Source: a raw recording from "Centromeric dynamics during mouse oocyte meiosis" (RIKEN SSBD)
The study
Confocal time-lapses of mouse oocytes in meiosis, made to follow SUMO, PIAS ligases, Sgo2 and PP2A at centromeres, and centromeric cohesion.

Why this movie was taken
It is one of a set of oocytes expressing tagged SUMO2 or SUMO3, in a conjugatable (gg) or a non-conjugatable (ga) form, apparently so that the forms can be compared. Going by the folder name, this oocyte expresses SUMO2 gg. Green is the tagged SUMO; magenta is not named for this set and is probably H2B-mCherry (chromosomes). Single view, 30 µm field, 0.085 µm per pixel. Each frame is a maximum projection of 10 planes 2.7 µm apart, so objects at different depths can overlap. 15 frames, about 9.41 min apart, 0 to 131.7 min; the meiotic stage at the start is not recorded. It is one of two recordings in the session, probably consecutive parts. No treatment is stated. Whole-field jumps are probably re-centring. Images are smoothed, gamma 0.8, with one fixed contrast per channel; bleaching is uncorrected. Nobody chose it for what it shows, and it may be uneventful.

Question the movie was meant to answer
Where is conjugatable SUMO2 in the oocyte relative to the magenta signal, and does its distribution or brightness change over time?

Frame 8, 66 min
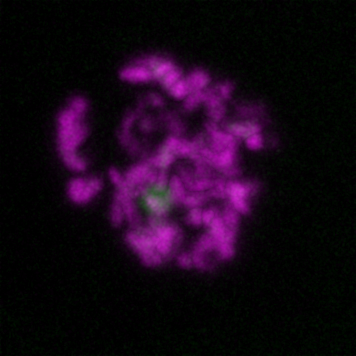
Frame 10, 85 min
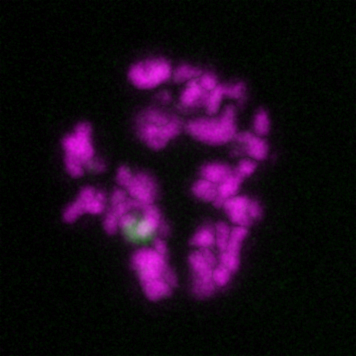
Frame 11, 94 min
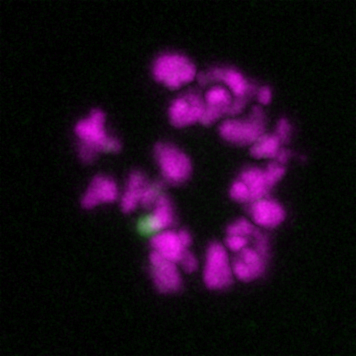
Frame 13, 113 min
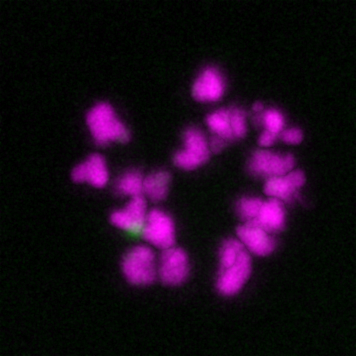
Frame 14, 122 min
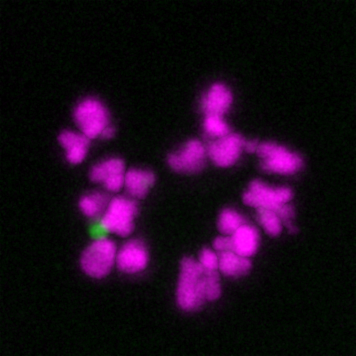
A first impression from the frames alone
A compact SUMO2 body survives envelope breakdown, shrinks and ends off the chromosomes. Frames: after the soluble pool is lost, one SUMO2 patch persists, contracts from about 2.4 to 1 µm, and by 132 min shows almost no chromatin overlap in the projection while still moving with neighbouring chromosomes. Because a maximum projection can create overlap but not hide it, the final separation is firm. Over the same period the SUMO2 signal on chromosomes fades. Inference: a condensate of nuclear or nucleolar remnant material, a PML-like body, or an overexpression aggregate, loosely held by the spindle periphery. Summary comparison: a similar body appears in two of three other conjugatable oocytes and in neither non-conjugatable SUMO3 oocyte, so conjugation may be needed, but numbers are small and expression may differ.

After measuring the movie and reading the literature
A SUMO blob outlasts the oocyte nucleus
In four of five recordings of maturing mouse eggs making a taggable SUMO protein that can attach to other proteins, one round SUMO-rich blob stayed after the nucleus opened, shrank and came off the chromosomes, and in three of the four it then faded; what it is made of is not known.

Some tests came out against the reading or could not be run. No marker, endogenous staining, photobleaching or matched SUMO2 ga control exists here. The main movie's nucleolar origin is unproven: after registration the bright frame 7 patch lands 3.5 µm from the frame 8 body, and another patch lands nearer. One conjugatable oocyte, L25, has no body.

What is seen is still clear. When the germinal vesicle envelope opens, nearly all tagged SUMO2 leaves the nuclear region within two frames. A weak coat on chromatin, several small patches and one larger body remain. Tracked securely from frame 8 to 15, the body narrows from 2.2 to 1.2 µm and its peak more than doubles. It ends 0.9 µm outside the chromosome mask, with magenta at 0.18 of the chromosome median. Chromosomal SUMO falls about threefold over frames 7-15.

A persistent body occurs in 4 of 5 conjugatable movies opened, one of which (L20) may not be independent. All 4 bodies shrink and lose chromatin overlap. Three of 4 end outside the chromosome figure; L18's stays inside. Three of 4 lose signal and become undetectable: roughly 65-85 min (L18) and 95-105 min (L15) after the soluble pool is lost, and about 86 min into L20, whose breakdown was not filmed. The main body keeps its projected signal through the last frame, so densification without loss is 1 of 4. With planes 2.7 µm apart it may be a sampling effect. The non-conjugatable L6 shows nucleolar patches just after breakdown but no lasting body; a spike test shows one at 30% strength would be found.

I favour a SUMO-rich remnant or condensate of nuclear material that is shed and usually dissolved, probably revealed or enlarged by the tag (inference, about 55%). An expression-driven aggregate remains a serious rival (about 25%): SUMO-only bodies exist before breakdown in L18 and L15, and expression cannot be matched. A PML body is unlikely on published grounds. Dependence on conjugation is not supported: 4 of 5 against 0 of 1, and p = 0.14 even with the first reader's second negative.

The source paper was not found; its Figure S1C may show these oocytes. The nearest paper opened, PMC9194678, shows endogenous SUMO in nucleolar dots, heterochromatin and around meiotic chromosomes in fixed oocytes. What is left as new is the live sequence. Six further searches found no description of it, though several papers were read only in part. The next test is endogenous SUMO2/3 staining with nucleolar markers one hour after breakdown.

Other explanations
(1) Aggregate or condensate caused by overexpressed SUMO, about 25%. For: exogenous protein; SUMO-only bodies before breakdown in L18 and L15. Against: fades within about 1.5 h in 3 of 4; L25, with nuclear green as high on its own scale, has none. Per-movie contrast prevents matching expression, so this rival is not excluded.
(2) PML-type mitotic body, about 7%. For: SUMO-rich, leaves chromatin. Against: mouse oocytes reported without PML bodies (PMC9194678); mitotic PML accumulations are de-SUMOylated (PMC6721746). No PML marker here.
(3) Pericentromeric cluster or loose DNA, about 6%. For: DNA-rich candidate patch at frame 7. Against: magenta 0.02-0.18 of chromosomes at the end, 4 of 4. H2B-poor material is not excluded.
(4) Spindle-pole or MTOC-associated SUMO, about 5%. For: 3 of 4 end at or beyond the edge of the figure. Against: single, starts among chromatin, fades; no marker.
(5) Imaging artefact, about 2%. Against: unsaturated in the main movie, independent of magenta, repeats.
REQUIREMENT FOR CONJUGATION: not supported. 4 of 5 against 0 of 1 opened; adding the first reader's unopened second negative, one-sided exact p = 5/35 = 0.14. The L6 null excludes only bodies above about 10-30% of the main body's strength, and two of its frames are black. No SUMO2 ga movie is available.

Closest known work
Nearest: PMC9194678 (opened, Abstract and part of Results), fixed mouse oocytes. Endogenous SUMO2/3 with PML-client proteins forms dots in the nucleolus of maturing oocytes and lies on pericentromeric heterochromatin and the perinucleolar rim; after resumption PML and SUMO gather around chromosomes; no endogenous PML bodies. Same: SUMO in nucleolus, heterochromatin, around chromosomes. Left as new: the live sequence of one body outlasting breakdown, shrinking, coming off chromatin and fading.
PMC6721746 (opened, passages): PML bodies survive envelope breakdown in mitotic cells and move to cytoplasm. Same: nuclear body outlasting the envelope. Differs: PML, somatic cells, de-SUMOylated.
PMC4616058 (opened, passages): SENP3 outside the nucleolus, then at chromosomes and spindle in mouse oocytes. No SUMO body in passages read.
PMC8082495 (opened, passages): fibrillarin-GFP nucleolar dots in live oocytes; no SUMO, no remnant tracked in passages read.
PMC6138424, PMC5222697 (search openings only): SUMO ring complexes on C. elegans oocyte chromosomes; chromosome-bound.

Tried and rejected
Bleaching as cause of shrinkage here: rejected, peak rises while size falls; not rejected as a contributor to the fading in L18, L15 and L20. Magenta bleed-through: rejected, magenta lowest when green is highest. Saturation: none in the main movie after frame 5; present in L20, so its widths and totals are approximate. Separation as mere spreading of chromosomes: rejected from frame 8 (0.50 to 1.21), but frame 7 (0.81) goes against a steady outward path and L18 ends inside (0.78).
PROJECTION: a maximum projection can create overlap with chromatin (frames 7-13) but not hide chromatin sampled in the stack, so the final separation stands; planes 2.7 µm apart can miss part of an object, so totals, the frame 13 dip and the 'no loss' result could be sampling effects, and loss in other movies could include leaving the z range.
SPIKE TEST in L6: full and 30% bodies recovered (about 77 and 23 against a maximum of 6-7), 10% marginal, 5% missed.
FRAME 7-8 LINK: tested and failed to confirm. Automatic detection at frames 6-7 also chose other maxima.

